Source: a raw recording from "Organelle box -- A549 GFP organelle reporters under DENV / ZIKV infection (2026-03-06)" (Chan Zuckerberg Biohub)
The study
Live A549 human lung adenocarcinoma cells, each well carrying one GFP-tagged organelle marker, were imaged in 3D every 6 hours on a spinning-disk confocal in two uninfected wells, a dengue-virus well and a Zika-virus well.

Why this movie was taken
It is one of 9 fields from the dengue well C2 with this marker, part of a collection for comparing organelles across conditions; it was not chosen for what it shows. Two grey panels show the same field. Left: GFP-tagged TOMM70, a marker for the mitochondrial outer membrane, as a maximum projection that may not span the whole cell depth, shown with gamma 0.7; the brightest parts can saturate. Right: label-free phase, one plane, reconstructed from brightfield. 0.353 µm per pixel; fluorescence is reduced in size. Four frames, at 0, 6, 12 and 18 h after the first; filming began a few hours after virus was added, dose not given. No channel reports which cells are infected. Cells can move, divide or detach unseen between frames. No correction for bleaching, drift or focus.

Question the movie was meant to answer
Do the mitochondrial marker's distribution and brightness, and the cells' shape and number, change over 18 h in a dengue-exposed well, and if so how?

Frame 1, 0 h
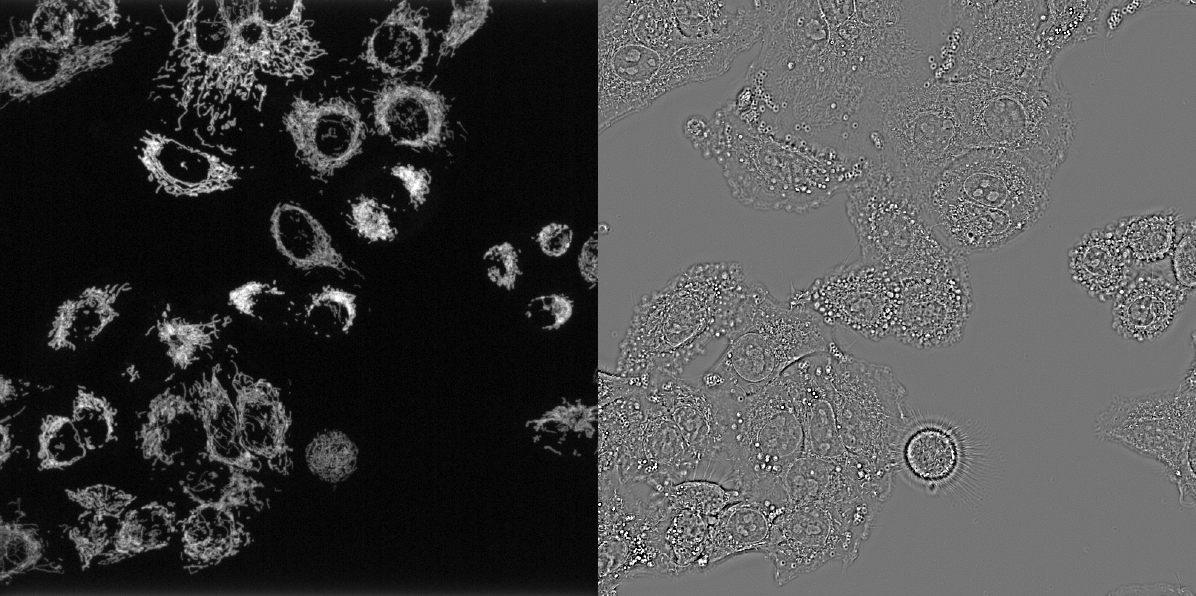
A549 cells, epithelial cells from a lung tumour, grow here as flat islands with open substrate between them. TOMM70 is an import receptor on the mitochondrial outer membrane that accepts chaperone-delivered precursor proteins, and it also helps relay antiviral MAVS signals. The tagged protein therefore outlines the mitochondria but does not report their membrane potential or respiration. Fusion, fission and transport along microtubules normally keep this network changing. Dengue replicates on remodelled ER, which contacts mitochondria; in other work its proteins have been linked both to mitochondrial elongation and to mitofusin cleavage. The experiment asks whether such remodelling, or cell loss, develops here.

The population is already mixed. Well-spread cells carry separate, long tubules reaching toward their edges, while others hold theirs in a ring around the nucleus. Several smaller, granule-rich cells pack mitochondria into dense, bright caps beside the nucleus, where overlap in the projection could add to the brightness. One cell has rounded up, still tethered by fine retraction fibres, with mitochondria dispersed throughout; it is probably in mitosis, though detachment before death is possible. Only hours after virus addition, the compact cells may be stressed, thicker or simply variable, so their state cannot be assigned to infection.

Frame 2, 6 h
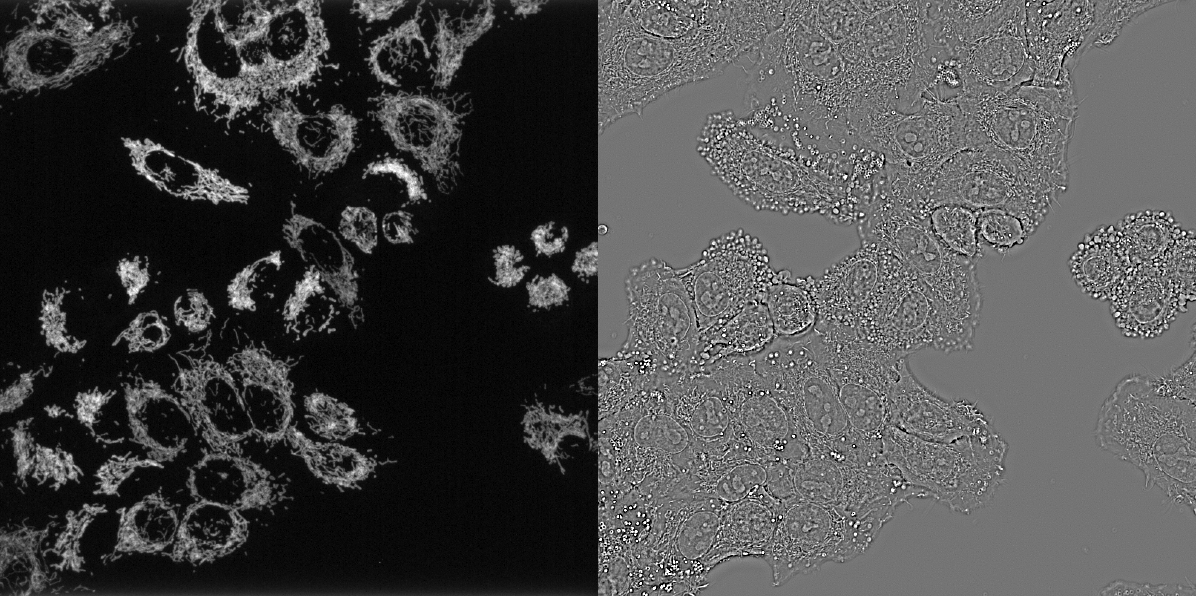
The population is still proliferating, with no evident wave of death. Where the rounded cell stood beside the lower island, two adjoining, spreading cells now lie, each with a tubular network around its nucleus. This strongly supports the mitosis reading over dying detachment, with mitochondria shared between the daughters. Two more pairs of small, sharply bordered cells within the islands are probably recent daughters too, although their divisions fell between frames.

Mitochondria reorganise differently from cell to cell. In the large cell or cells at the upper edge, three nuclei now share one dense mitochondrial collar in place of long radiating tubules. The separate elements at its fringe have shortened, from a typical 2.5 to 3 µm with some far longer to about 1.5 µm, so fission probably acts alongside retraction along microtubules. Many neighbours keep long tubules, so fragmentation is not general. The granule-rich central pair looks flatter, its mitochondria still gathered to one side. Elsewhere bead-like granules increase: they now crowd the border of the elongated cell at the gap, whose mitochondrial network stays intact, and the isolated four-cell cluster remains compact and studded with them. This surface or vesicle state therefore varies independently of the network. Infection could contribute, but division, spreading and ordinary stress could too.

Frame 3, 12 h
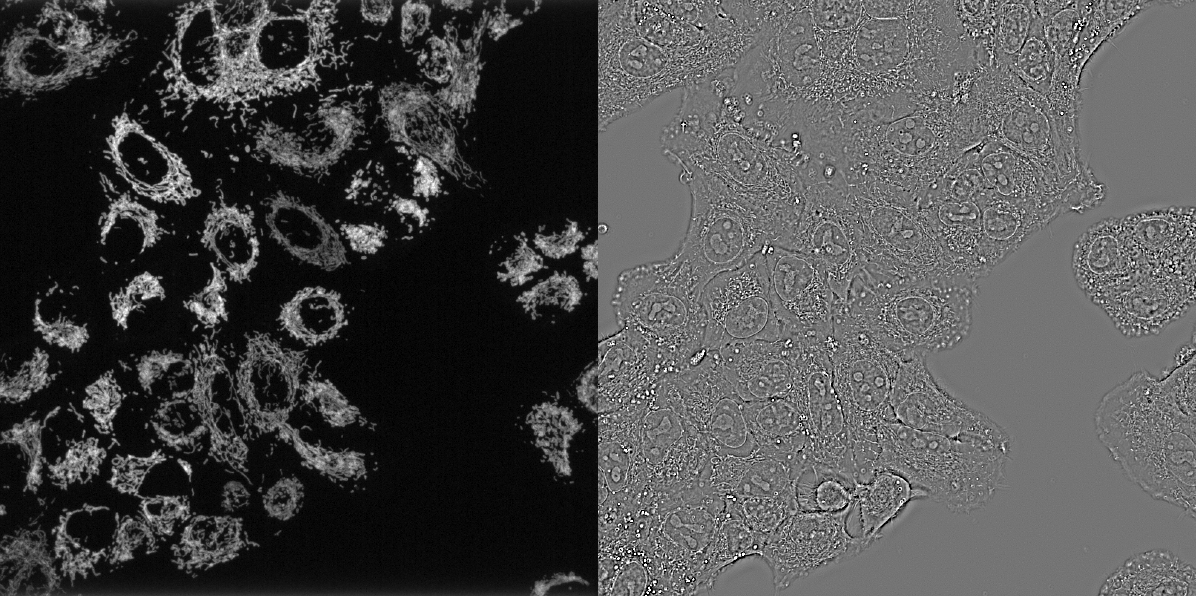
The islands close into a more continuous sheet, mainly as existing cells spread and move. Cells now fill the notch between the upper and lower islands; the small pair and granule-rich neighbours that bordered it account for most of them, and they have flattened and lost most of their conspicuous granules. The isolated cluster has also spread into a smoother-edged patch. This weakens the idea that these compact cells were on an irreversible path to death. A new pair of small, sharply bordered cells at the lower island's edge, each with a compact mitochondrial network, probably reflects another recent division.

Mitochondria remain heterogeneous. In the large upper cell or cells, the shared collar persists and its fringe still consists of separate short rods, typically about 2 µm and no shorter than at 6 h. The long tubules have not returned, but shortening has not progressed either. The neighbouring elongated cell, now broader, keeps interconnected tubules around its nucleus. The small pair on the upper island has flattened, its mitochondria gathered into compact clumps beside the two nuclei. Next to it, where one cell held a dense crescent, two nuclei now lie: one beside a bright cap, the other among scattered mitochondrial fragments. Division or migration could explain the extra nucleus. No shared mitochondrial collapse or dimming marks an infection response.

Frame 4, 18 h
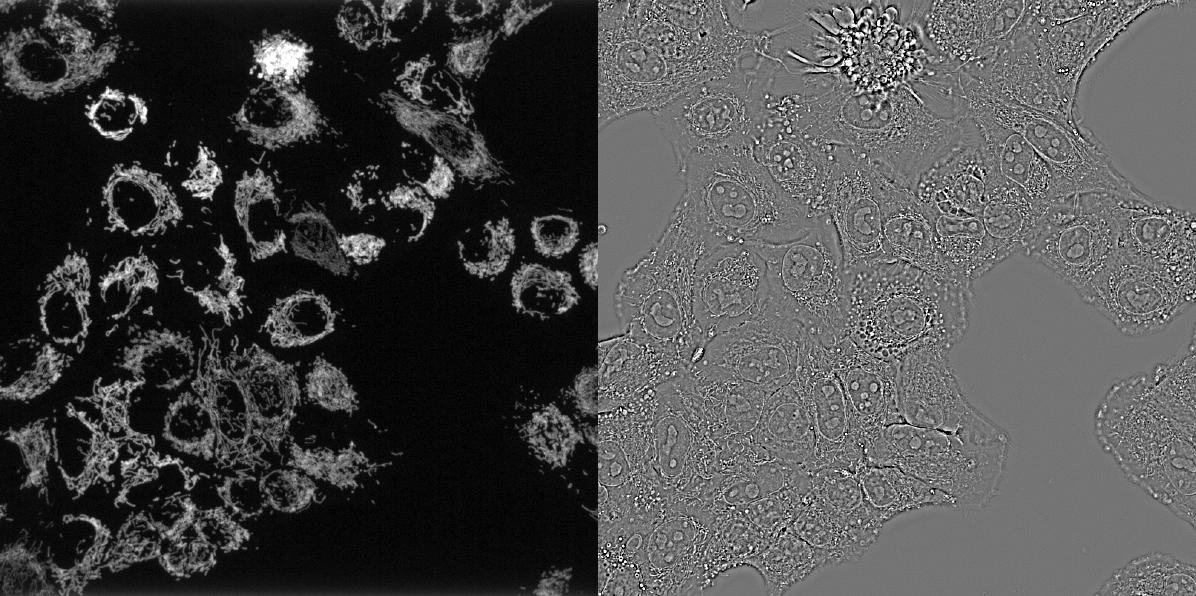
One large cell has probably begun to die while the sheet keeps consolidating. Where the upper cell or cells with shortened mitochondria lay flat, a rounded body now stands, studded with blebs and trailing thick retraction processes, with TOMM70 packed into a saturated mass. Its summed signal does not exceed that of the flat area it replaced, though saturation hides some, so compaction can explain the brightness without more marker. The irregular blebbing favours apoptosis over mitosis, though neither is proven. The mitochondrial shortening held steady beforehand, so its link to this death is uncertain.

This is not general: the adjacent cell keeps its perinuclear network. The isolated cluster has spread into contact with the main sheet, its mitochondria opening from clumps into rings around nuclei. At the upper left, two small cells with bright, compact networks are probably daughters of the elongated cell there.

Two cells have gained vacuoles beside the nucleus. One, at the sheet edge, also regains surface granules but retains a tubular mitochondrial ring. The other, in the upper island, lies where scattered fragments surrounded a nucleus at 12 h, and its mitochondria are still sparse and broken. Vacuoles therefore occur with either network state. With most networks intact, 18 h shows individual variation and one likely death, not a dengue-specific shift.

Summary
TOMM70 receives precursor proteins at the mitochondrial outer membrane, so its tagged form traces a network shaped by fusion, fission and microtubule transport, and by the shape of the cell around it. At 0 h, flat islands held cells with long tubules, perinuclear rings or dense caps, plus one rounded cell with dispersed mitochondria. By 6 h two spreading cells lay in its place, supporting a completed mitosis, and further small pairs suggested more divisions. In the large upper cell or cells, long tubules gave way by 6 h to a dense collar with short fringe elements, which persisted without further shortening at 12 h. Granules first increased in some cells at 6 h, then most granule-rich cells flattened and lost them; the islands joined, and the isolated cluster reached the main sheet by 18 h. At 18 h a blebbed, rounded body with saturated TOMM70 stood at the upper site, probably a dying cell, and two cells carried vacuoles, while most neighbours kept spread networks. The system mainly proliferated and consolidated, with mitochondria remodelling cell by cell.

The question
Mitochondrial distribution and cell shape change, but no shared mitochondrial shift appears. Caps open into rings in several cells (0 to 18 h), tubules shorten in the upper cell or cells (by 6 h), and many networks stay tubular throughout. Mean TOMM70 signal within mitochondria falls only about 5%, and by a similar 6 to 7% in two fields of an uninfected well; the saturated mass at 18 h could reflect compaction. Cells appear more numerous, through probable divisions and perhaps immigration, and they spread from about 60% to 75% of the field. Three uninfected fields filled in comparably (48 to 58% at first, 65 to 81% at 18 h) and also showed caps, rings, rounded cells and granule-rich cells. One death is likely. The movie answers partly: it shows what changed in this field and nothing that clearly sets it apart from those controls, but a few fields and no infection marker cannot exclude a dengue effect.

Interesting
1. Mitochondria in the upper cell or cells had shortened by 6 h, then held steady until a rounded, blebbed body replaced them by 18 h. Fragmentation may precede death, but the plateau argues against steady progression; confidence is low, because identity across 6 h gaps is uncertain. In other work, A549 cells with a dominant-negative mitofusin 1 had fragmented mitochondria and more caspase-3 activation under dengue infection (PMC4696832). Imaging every few minutes with a caspase reporter and dengue antigen staining could test order and cause.

2. Large vacuoles appear at 18 h in an edge cell that retains a mitochondrial ring, and in an upper-island cell whose mitochondria were probably already scattered at 12 h. The vacuoles are fairly clear; their origin is not. They could be swollen ER, endosomes or macropinosomes, related to virus or not; an uninfected field also has a cell packed with dark, vacuole-like pockets at 18 h. ER and endosomal markers plus viral staining, counted across wells, would discriminate.

3. Surface granularity looks reversible. The elongated cell gains beads by 6 h and loses them by 12 h; the edge cell loses them by 12 h and regains some by 18 h. In an uninfected field two spread cells become densely beaded at 12 h and partly clear by 18 h. This argues against infection, or one-way recovery from seeding, as the sole cause. Surface blebs, vesicles and lipid droplets remain possible; membrane, lipid-droplet and lysosome dyes with faster imaging could separate them.

